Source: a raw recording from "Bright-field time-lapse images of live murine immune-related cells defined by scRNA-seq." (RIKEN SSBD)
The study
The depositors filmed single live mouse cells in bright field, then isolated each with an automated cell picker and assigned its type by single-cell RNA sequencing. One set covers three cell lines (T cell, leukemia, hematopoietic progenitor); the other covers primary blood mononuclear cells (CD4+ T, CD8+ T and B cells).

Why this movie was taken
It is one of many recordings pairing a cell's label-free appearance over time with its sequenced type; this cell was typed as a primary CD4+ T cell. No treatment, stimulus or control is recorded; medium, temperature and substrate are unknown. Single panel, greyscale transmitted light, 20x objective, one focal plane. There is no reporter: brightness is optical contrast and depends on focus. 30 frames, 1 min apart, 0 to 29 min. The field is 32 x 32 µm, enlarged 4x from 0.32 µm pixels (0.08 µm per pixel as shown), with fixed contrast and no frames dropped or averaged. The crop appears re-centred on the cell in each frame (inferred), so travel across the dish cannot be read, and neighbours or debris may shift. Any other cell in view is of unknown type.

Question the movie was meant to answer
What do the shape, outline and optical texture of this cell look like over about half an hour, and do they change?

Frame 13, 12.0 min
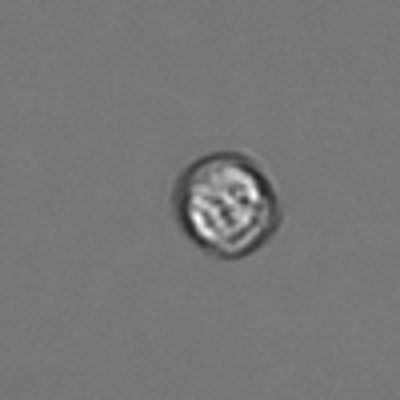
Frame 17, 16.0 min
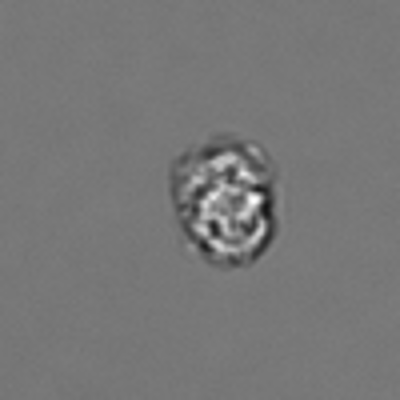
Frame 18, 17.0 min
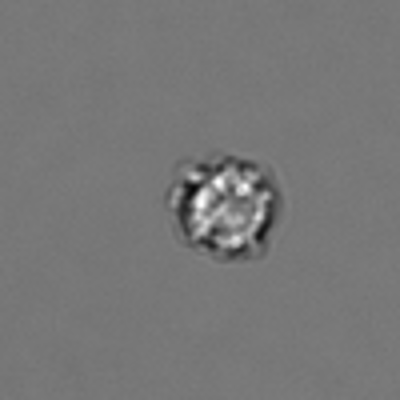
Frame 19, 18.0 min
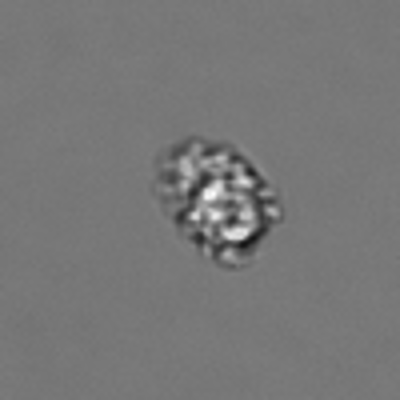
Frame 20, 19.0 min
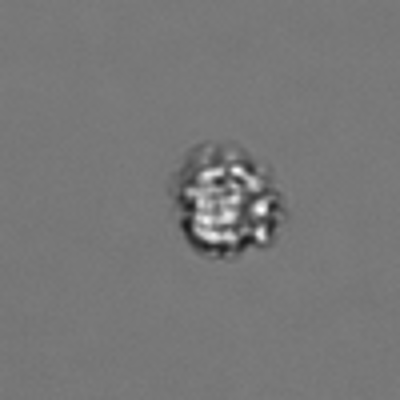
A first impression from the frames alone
Smooth sphere turns ragged all round within one frame, with no earlier bleb. Seen: at 14 min the T cell has an even, smooth rim. At 15 min the border is broken on several flanks, and knobs then come and go on many sides through 20 min. No front, uropod or isolated bleb precedes this. Known: apoptotic execution can raise cortical contraction sharply, for example through caspase-cleaved ROCK1. Light damage, acute stress or contact with a surface can also cause blebbing. Inference: the cell crossed a threshold affecting the whole cortex, and this did not spread from one weak site. Overlay of two exposures can lengthen an outline but cannot make a smooth border ragged. Apoptosis leads, without proof.

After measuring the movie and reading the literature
Smooth T cell turns rough, then spiky
In one recording, a round, smooth mouse T cell becomes knobbly between two pictures taken a minute apart, gets rougher over the next few minutes and ends covered in thin spikes, which looks most like an early stage of cell death, although nothing in the recording tests that.

This is one cell, with no counterpart in five other recordings, and no death marker was available. The one relevant test that could be run, shrinkage of the cell body, came out negative. The cause is therefore untested.

What is seen is clear enough. A blood CD4+ T cell is round and smooth at 14 minutes. One minute later its border is broken on several flanks, and knobs then change from frame to frame. Texture around the rim rises from 0.066 to 0.355; all 15 earlier frames are at or below 0.172 and all 15 later ones at or above 0.302.

The claim that it turned ragged all round within one frame must be narrowed. Five of twelve sectors are rough at 15 and 16 minutes, nine at 17, eleven at 20 and twelve by 23. Images a minute apart cannot exclude spread from one site. A threshold affecting the whole cortex is inference, and the sector count speaks against full simultaneity.

The movie also appears to contain blended exposures. A large lobe beside the cell during the first twelve minutes strengthens as background noise falls, and ghost and noise change together in two other movies. I infer that it is a ghost rather than a bleb. Could blending make the raggedness? Noise is flat from 13 to 15 minutes, so blending did not start then. Simulated blends of smooth frames rarely, but sometimes, reach the texture of 15-16 minutes. From 17 minutes, 13 of 13 frames exceed every simulation on at least one measure. The event is real; its exact first minute is less certain.

Afterwards a pale vesicle appears and then seems stalked, thin radial processes form, and the image becomes nearly fixed. Blebbing followed by thin protrusions is the order described for apoptotic T cells in the nearest paper opened (PMC4490561). Caspase-cleaved ROCK1 drives apoptotic blebbing in fibroblasts (PMC8087448), but nothing here tests it.

Apoptosis leads at about 60%. Against it are the absent shrinkage, no clearly released fragments, a transcriptome good enough for typing, and two motile CD8+ T cells that are equally rough and later become rounder. Living primary T cells can also bleb while migrating (PMC7028084). Activation on contact and non-apoptotic stress remain possible.

The record does not mention the event, and no source paper was found. What is left as new is one well-timed, unlabelled example of a known kind, and a caution that apparent lobes in this dataset may be ghosts, recognisable by an accompanying drop in background noise.

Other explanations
(1) Live-cell change: settling, activation, ruffling and filopodia, about 24%. For: 2 of 5 other cells, both motile CD8+, are as rough and later become rounder; no shrinkage; the ghost offset disappears by eye by 14 min, compatible with settling. Against: no sustained polarisation; ends with radial spikes and little motion.
(2) Non-apoptotic stress (light, temperature, osmotic), blebbing then spiky, about 13%. For: conditions unrecorded; no shrinkage. Against: 3 of 5 other cells stay smooth, though their conditions are also unknown.
(3) Focus change or blended exposures as the whole cause, about 3%. For: blending is inferred in this movie, and 15-16 min lies within the extreme of simulated smooth blends. Against: flat noise at onset; 13 of 13 frames from 17 min exceed the simulated maximum on at least one measure. Blending may exaggerate fine texture and make knobs look more numerous, and could shift apparent onset between 15 and 17 min.

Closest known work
Nearest: PMC4490561 (opened in passages). Apoptotic T lymphocytes undergo dynamic blebbing, then form string-like apoptopodia; Jurkat cells do not normally make beaded ones unless blebbing is blocked and PANX1 inhibited. Same: order of blebbing then thin protrusions. Different: induced apoptosis, mostly Jurkat/THP-1, with markers. Left as new: only one untreated primary mouse CD4+ cell filmed through the onset, with no marker.
PMC6288192 (opened in passages): Jurkat blebbing and three-step disassembly; cites T cells and thymocytes. Same kind, different cells and induction.
PMC8087448 (opened in passages): caspase cleavage of ROCK1 needed for forceful contraction and blebbing in fibroblasts; untested in this cell.
PMC12384366 (opened in passages): label-free HeLa apoptosis, spikes spreading from 80 to 150 min, then blebs. Opposite order, slower.
PMC7028084 (opened in passages): blebs in living primary CD8+ T cells with reduced Arp3, at the leading edge. Blebs alone do not mean death.
PMC3660248 (opened in passages): thymocyte death timeline; no comparable sequence in those passages.

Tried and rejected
Body-area shrinkage test: came out against apoptotic shrinkage. 'Strong' contrast area fell 53 -> about 33 um2 but depends on contrast, so not used. Repeated frames: none flagged. Coarse outline solidity: too blunt for small knobs. Outline residual: inflated by ghosts and fringes (main 0.219 at 0 min; plate3_33 up to 0.311), not a clean baseline. Protrusion area also reached 4.0-6.4 um2 at 1-2 min because of the ghost. Early lobe as bleb or second cell: disfavoured, not excluded; its strength tracks background noise in three movies. A two-exposure blend does not fit plate7_40 fully: its noise falls to 0.52 of the start, below the 0.71 limit for two equal exposures, so more planes or extra smoothing are likely.

